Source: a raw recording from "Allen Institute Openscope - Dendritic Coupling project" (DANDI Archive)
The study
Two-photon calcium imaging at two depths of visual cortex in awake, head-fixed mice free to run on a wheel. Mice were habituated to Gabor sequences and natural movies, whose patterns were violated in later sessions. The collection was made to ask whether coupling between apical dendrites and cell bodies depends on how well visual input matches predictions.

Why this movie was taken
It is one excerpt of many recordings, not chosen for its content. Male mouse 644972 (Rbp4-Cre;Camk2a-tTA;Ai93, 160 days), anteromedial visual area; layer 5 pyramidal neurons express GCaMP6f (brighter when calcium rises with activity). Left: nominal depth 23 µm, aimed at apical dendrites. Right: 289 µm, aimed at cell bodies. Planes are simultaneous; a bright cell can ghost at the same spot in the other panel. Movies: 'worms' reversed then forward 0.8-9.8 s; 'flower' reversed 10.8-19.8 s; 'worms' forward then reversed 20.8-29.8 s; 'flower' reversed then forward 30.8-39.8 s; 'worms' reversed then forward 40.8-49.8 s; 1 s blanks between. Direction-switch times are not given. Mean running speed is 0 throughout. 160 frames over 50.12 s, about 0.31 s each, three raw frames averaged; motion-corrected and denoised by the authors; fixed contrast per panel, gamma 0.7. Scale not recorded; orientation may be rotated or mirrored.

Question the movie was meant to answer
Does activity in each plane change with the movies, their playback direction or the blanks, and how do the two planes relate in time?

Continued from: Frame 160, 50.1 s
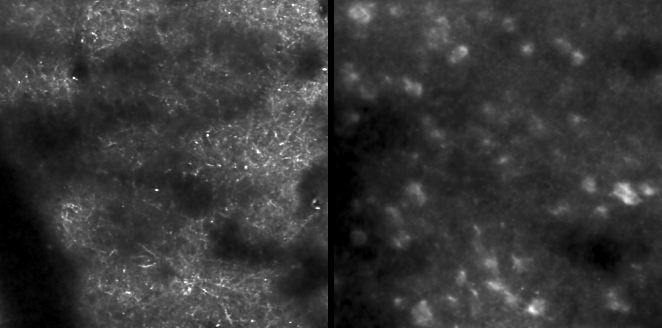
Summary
Layer 5 pyramidal neurons integrate inputs along dendrites reaching the pia. Somatic GCaMP6f mainly reports spiking; tuft calcium can come from synaptic input, dendritic spikes or back-propagating action potentials. In this still mouse, both compartments showed sparse, brief events over a stable background. Single somata brightened within 0.3-0.6 s, then mostly cleared over about a second, as short bursts would. The edge cell fired for about four seconds early in the first "worms", with a second rise at 5.7 s, and burst again at 33.7 and 45.4 s. The clustered pair held a high baseline and added transients at 6.9, 29.3 and 35.3 s.

Small groups of somata fired together with tuft branches at 6.3-7.3 s (the largest event), 11.7, 15.4-15.8, 21.8, 33.4-33.7, 35.3-35.9, 37.8 and 40.3 s, with lulls around 8.2-9.1, 24.9-26.2 and 43.5-44.8 s. Some events were one-sided: tuft branches with little somatic counterpart (14.2-14.5, 27.4-28.1, 42.6, 49.2 s), and somata with little tuft activity (29.3-29.6, 47.0-47.3 s).

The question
The planes rise and fall together. The active area in the two planes correlates at r = 0.76 over the clip, against at most 0.29 when one record is shifted in time. It is still 0.73 using only tuft regions away from active somata's matching positions, so ghosting does not explain it, and nothing dims during the tested bursts, so tissue movement is unlikely. The correlation is highest at zero lag and falls about equally on both sides, so neither plane leads by a full 0.3 s sample; order within a sample is unresolved. Three other recordings from this dataset gave 0.53-0.65.

I found no consistent change with movies or blanks. Bursts came about a second after two onsets (11.7, 21.8 s), but activity 0.6-1.4 s after all five onsets was no greater than at random times, and the burst at 40.0-40.3 s as a blank began had no equal at other offsets. The two reversed-then-forward "worms" presentations evoked unrelated patterns in both planes. With five presentations, weak responses could be missed. Direction is unresolved, because switch times are unknown and repeats few.

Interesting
1. The same tuft branches fired together repeatedly: three separate branches at 21.8 and 35.9 s, and two distant puncta at 6.3-6.9 and 35.3 s. They could be one cell's tuft, since sister branches in V1 correlate at about 0.92 [PMC6974354], or different cells sharing input. I am confident of the repeats, not the cause. Sparse labelling with tracing would settle it.

2. Tuft segments flared while visible somata stayed quiet (27.4-28.1, 42.6, 49.2 s), and somata fired with quiet tufts (29.3, 47.0-47.3 s). In V1, about 40% of somatic events fade before the tuft but only 1.4% of tuft events lack a somatic one [PMC6974354]. So out-of-plane parents probably explain many tuft-only events, and attenuated back-propagation or out-of-plane tufts the somatic ones. Imaging traced tuft-soma pairs, then blocking NMDA receptors locally, would test this.

3. The clustered pair's high baseline could mean tonic firing, high indicator expression or impaired calcium handling. The baseline and its added transients are clear; the cause is not. Cell-attached recording and a calcium-independent reference fluorophore would separate these.

4. Adjacent somata often fired separately (11.7-13.6 s; the distant pair at 24.3 and 47.3 s). Neighbours may receive different inputs or belong to different Rbp4 subtypes. I am moderately sure of the independence. Pairwise correlations over many repeats, with retrograde labelling of projection targets, would test it.

